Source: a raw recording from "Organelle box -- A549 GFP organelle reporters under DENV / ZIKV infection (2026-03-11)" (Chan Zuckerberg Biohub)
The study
Live human lung adenocarcinoma cells (A549), each well carrying one GFP-tagged organelle marker, were imaged in 3D every 6 h on a spinning-disk confocal, either uninfected (two replicate wells) or infected with Dengue or Zika virus.

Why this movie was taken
It is one of 9 fields from the Zika well D6 with GFP-tagged GOLGA2, a Golgi apparatus marker; companion movies show Dengue (well C6) and uninfected wells (A6, B6) with the same layout and fixed contrast. It was not chosen for what it shows. Left panel: GFP, maximum projection that may not span the full cell depth, reduced in size, gamma 0.7, brightest parts may saturate. Right panel: the same field in label-free phase, one plane, reconstructed from brightfield. 0.353 µm per pixel. Only 4 frames, at 0, 6, 12 and 18 h after the first; filming began a few hours after virus was added, exact delay and dose not given. No channel reports which cells are infected. Cells can move, divide or detach unseen between frames. There is no correction for bleaching, drift or focus. Fields of one well may overlap and are not independent replicates.

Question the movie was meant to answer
Do the distribution and brightness of the Golgi marker, and the shape and number of cells, change over 18 h in the Zika well, and does any change differ from the uninfected wells?

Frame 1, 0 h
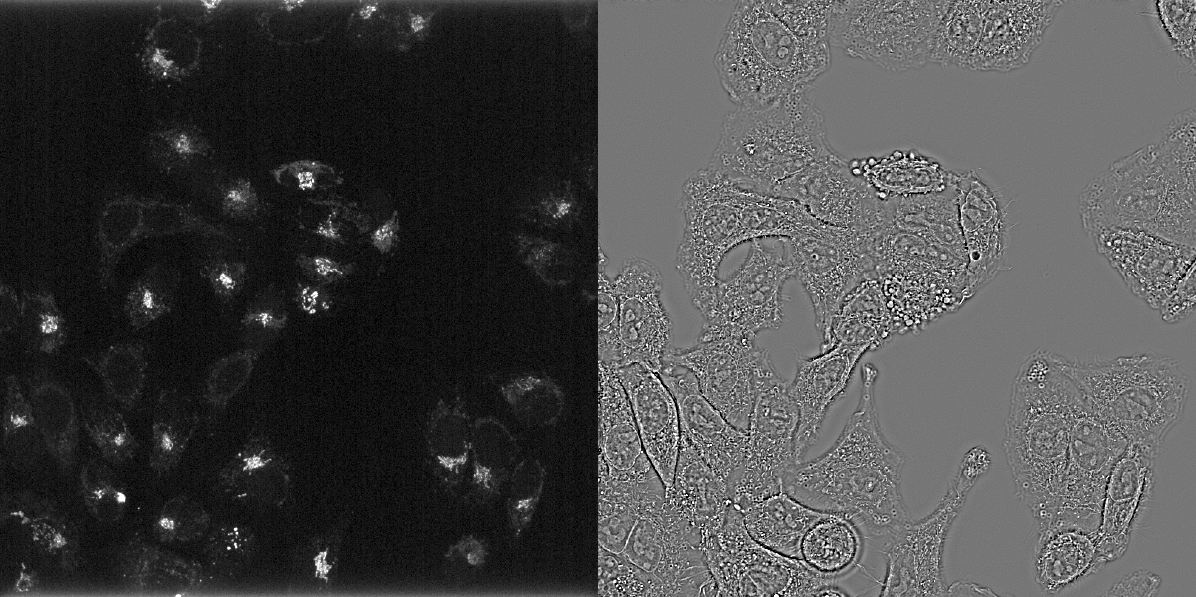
These A549 cells, a lung epithelial line, are growing as flat islands with open space between them. GOLGA2 (GM130) is a matrix protein on the cis face of the Golgi, where it helps tether incoming vesicles and link stacks into a ribbon that microtubules gather near the centrosome. Zika is known to replicate on ER membranes and send its particles through the Golgi, where furin cleaves prM. The experiment therefore asks whether infection disturbs this organelle and then the cells.

In most labelled cells the Golgi is still a compact cluster or short ribbon beside the nucleus, so any early infection has not broadly dispersed it. Several cells show only faint signal around a dark nucleus, without a bright ribbon, probably because tagged expression varies, though a Golgi outside the projected depth or already dispersed is possible.

A rounded cell low in the main island holds scattered GOLGA2 puncta, which fits the normal Golgi breakdown of mitosis, though no chromosomes are resolved to confirm it. At the island's free edge, a cell packed with vesicles or blebs has its Golgi in coarse globules, while another blebbed cell nearby keeps a compact one. Both look stressed, but this single time point cannot assign that to Zika.

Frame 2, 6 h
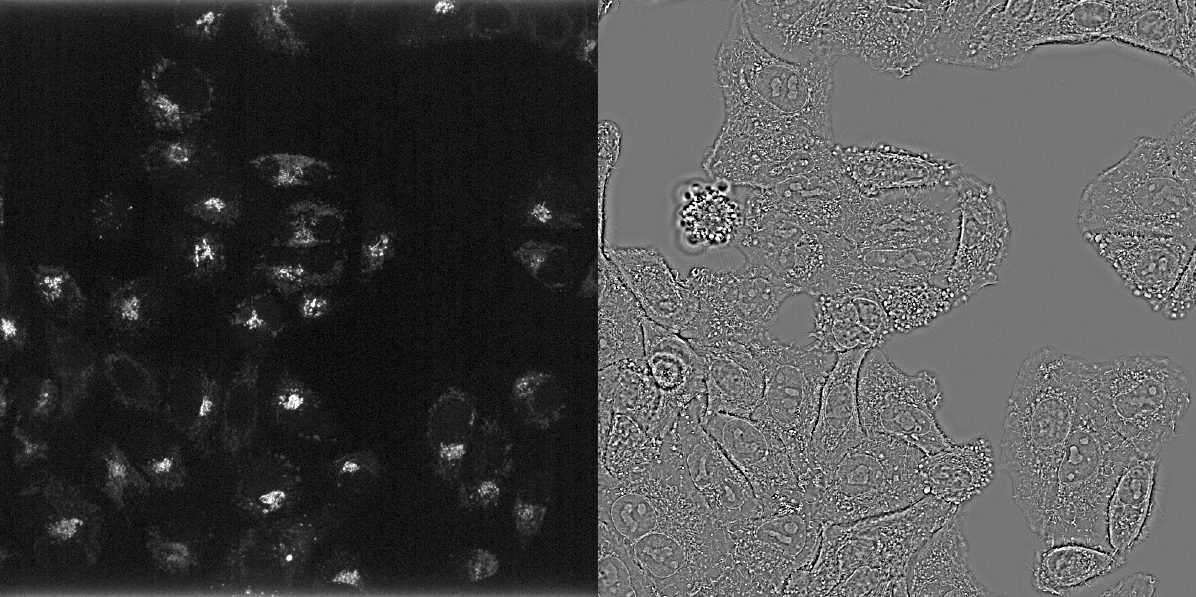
Over these 6 h most cells kept a gathered Golgi and stayed healthy enough to spread: the main island pushed into open space, its internal gap shrank, and covered area rose from about 60% to 71% of the field. Any Zika effect on the ribbon is therefore still not general.

One cell on the island's left edge probably died. A flat cell there with only faint perinuclear GOLGA2 has given way to a rounded, heavily blebbed body with a few dim puncta, which resembles apoptosis. Infection, background death and a cell arriving from elsewhere all remain possible.

The two stressed cells seen earlier survive, the upper with fewer blebs, the lower still packed with vesicles, so that state was not an immediate prelude to death. In the upper one GOLGA2 now spreads as a granular patch, and some neighbours look looser too; stress, virus or depth sampling could explain this.

The presumed mitotic cell is no longer round, consistent with division, but daughters cannot be identified. A flat cell near its site holds scattered GOLGA2 puncta and one bright globule about 2 µm across, perhaps a Golgi not fully reassembled or a clump of tagged protein. Another cell has rounded, with too little marker to show its Golgi.

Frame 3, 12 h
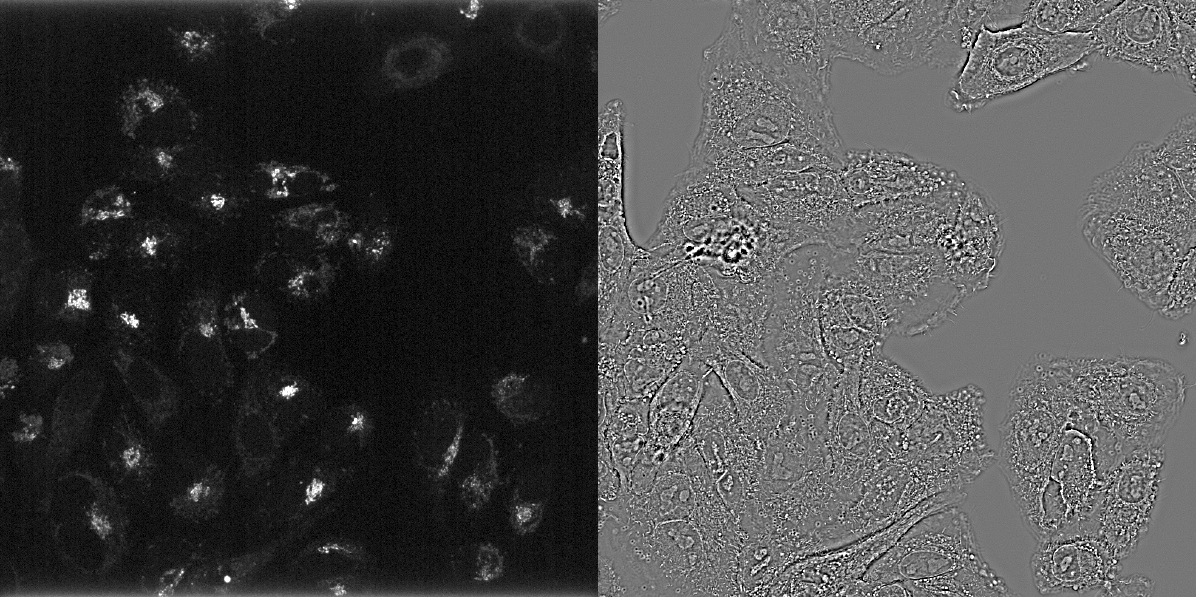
Through 12 h most cells still maintain a gathered, juxtanuclear Golgi while the epithelium keeps spreading: the main island's internal gap has closed. General Golgi breakdown or cell loss has therefore not occurred here.

The strongly blebbed body at the left edge has collapsed into dark globules, supporting death. A spread cell with a broad GOLGA2 ribbon now lies beside or beneath them, probably a neighbour moving in; engulfment cannot be judged.

The upper stressed edge cell has brighter ribbon pieces again, plus outlying fragments, so its granular patch was not a one-way dispersal. The lower one can no longer be followed: a smooth lamella covers part of its former place, while clustered vesicles and two separate Golgi clumps have appeared at the island's tip, nearly 30 µm away. It may have crawled there beside the tip cell, or the tip cell may itself have become vesiculated with a split Golgi. Looser Golgi also appear in the right-hand islands, but migration, shape change or virus could each remodel the ribbon.

An upper-edge cell, now extended into open space, shows a diffuse perinuclear halo without a ribbon. Dispersal or weak, mislocalised tag are both possible. The cell that was round at 6 h has flattened, consistent with completed mitosis, though no daughters can be assigned.

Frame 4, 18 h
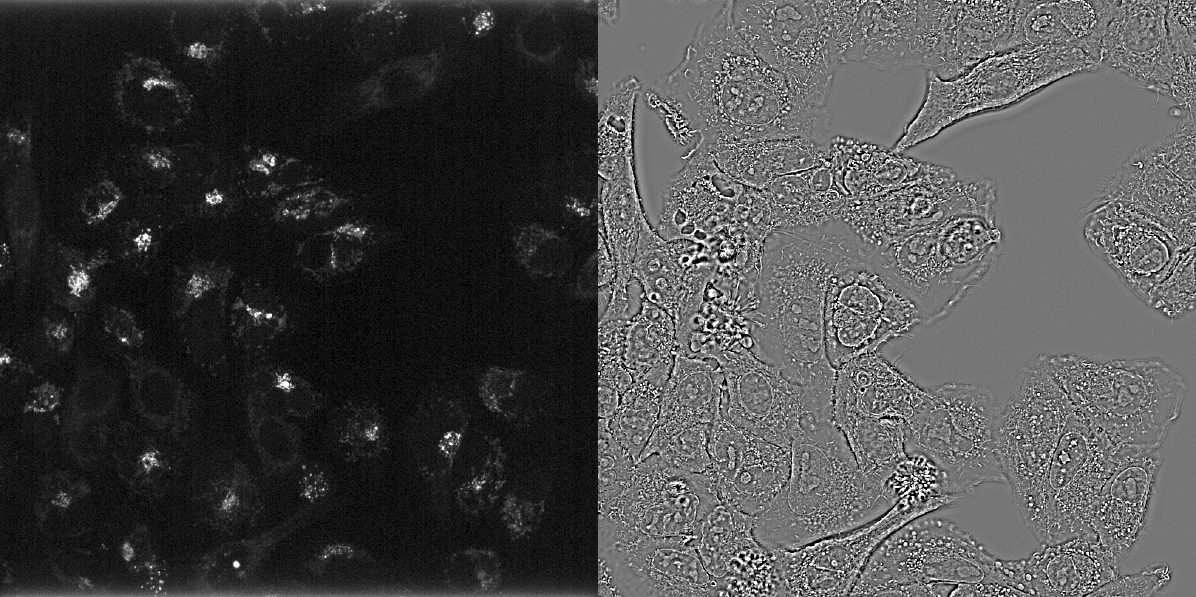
Between 12 and 18 h a few cells lost their Golgi ribbon as they began to bleb, while most kept a gathered Golgi. Near the main island's lower edge, where a compact ribbon sat at 12 h, scattered GOLGA2 puncta now coincide with a rounded, knobbly body; another like it lies further down. Blebbing favours apoptosis, in which caspases cleave golgins [PMC4635215], but without chromosomes mitotic dispersal remains possible. Below the earlier dead cell, a compact Golgi has faded to scattered signal with one bright spot as globules appeared there. Three uninfected fields show no comparable blebbed cells at this time; Zika could contribute, but one well cannot prove it.

Surviving cells also remodel. About 71% of bright Golgi now keep most of their signal in one piece, against 79% at 12 h. In the lower right island an elongated ribbon has gathered into a cluster of separate globules while a neighbour's compact Golgi has loosened. The upper stressed edge cell is compact again in two bright pieces. Where the cell round at 6 h had flattened, two faintly labelled cells lie side by side, probably its daughters.

The halo cell has stretched into a spindle reaching the main island, still without a ribbon, so it remains motile; weak tagging is probable. The lower right island now meets the main one, so spreading outpaces local losses.

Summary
These A549 epithelial cells spread and remodel while the Golgi, marked by GOLGA2 on its cis side, normally stays gathered beside the nucleus. Its ribbon depends on matrix proteins and microtubules, and is known to break up in mitosis and apoptosis. Zika particles mature through this organelle, so infection could disturb it; in Vero and BHK-21 cells GM130 was diffuse 48 h after Zika infection [PMC8648732].

At 0 h most labelled cells held compact Golgi. One round cell had scattered puncta, probably mitotic, and two edge cells were blebbed or vesiculated. By 6 h the islands had advanced and a left-edge cell had probably died. By 12 h its remains had collapsed, neighbouring cells occupied the site and the island's gap had closed. The upper edge cell's granular Golgi regained ribbon pieces, while its lower neighbour could no longer be followed. By 18 h two rounded, blebbed bodies held scattered puncta, and debris had appeared below the earlier death site. Most Golgi remained gathered, though more were in pieces, and two islands had met.

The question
This movie answers the question partly. GOLGA2 distribution loosens modestly: the share of bright Golgi with over 70% of their signal in one piece goes 92, 85, 79 and 71% at 0, 6, 12 and 18 h. Blebbed cells show the clearest scattering at 18 h, and individual cells also change in the opposite direction. In three uninfected fields, from both wells, the share is at least 94% at 18 h; two other Zika fields give 77% and 50%, but the 77% field was already at 69% at 0 h. Total brightness shows no steady trend. Signal per covered area falls about 17%, within the 3 to 23% fall of the uninfected fields, so spreading or bleaching may explain it.

Cells cover about 60% of this field at 0 h and 78% at 18 h; the uninfected fields also spread. Heavily blebbed cells or debris lie at four sites here at 18 h, including the earlier death, and appear in both other Zika fields, but no comparable blebbed cell appears in the uninfected ones. Unmodified A549 cells resisted low-dose Zika for days elsewhere [PMC7349056], so dose and strain matter. Net cell number was not measured, and division, migration and loss are confounded. The differences fit a Zika effect, but they come from one infected well and cannot be tied to infected cells.

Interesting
1. Around the dead cell, neighbouring cells contain or overlie dark globules at 12 h, and at 18 h large vacuole-like spaces appear there too. Neighbours may be engulfing the corpse; Zika is also known to cause ER-derived vacuoles in some cells [PMC6971992]. Confidence is low. Minute-scale 3D imaging with membrane, lysosome, ER and viral labels would separate these.

2. The upper stressed edge cell goes from compact Golgi to a granular patch at 6 h, back to ribbon pieces at 12 h, and to a compact pair of pieces at 18 h. Such dispersal may be a recoverable stress response. Confidence is moderate for the change, low for the cause. Frequent imaging with a second Golgi marker and a live infection reporter would test it.

3. The halo cell lengthens into a spindle and reaches the main island by 18 h without a visible ribbon. It may move with a dispersed Golgi, though weak or mislocalised tagging is more likely, because similar faint halo cells occur in uninfected fields from 0 h. Confidence in the missing ribbon is low. Tracking it, then staining endogenous GM130 and a trans-Golgi protein, would decide.

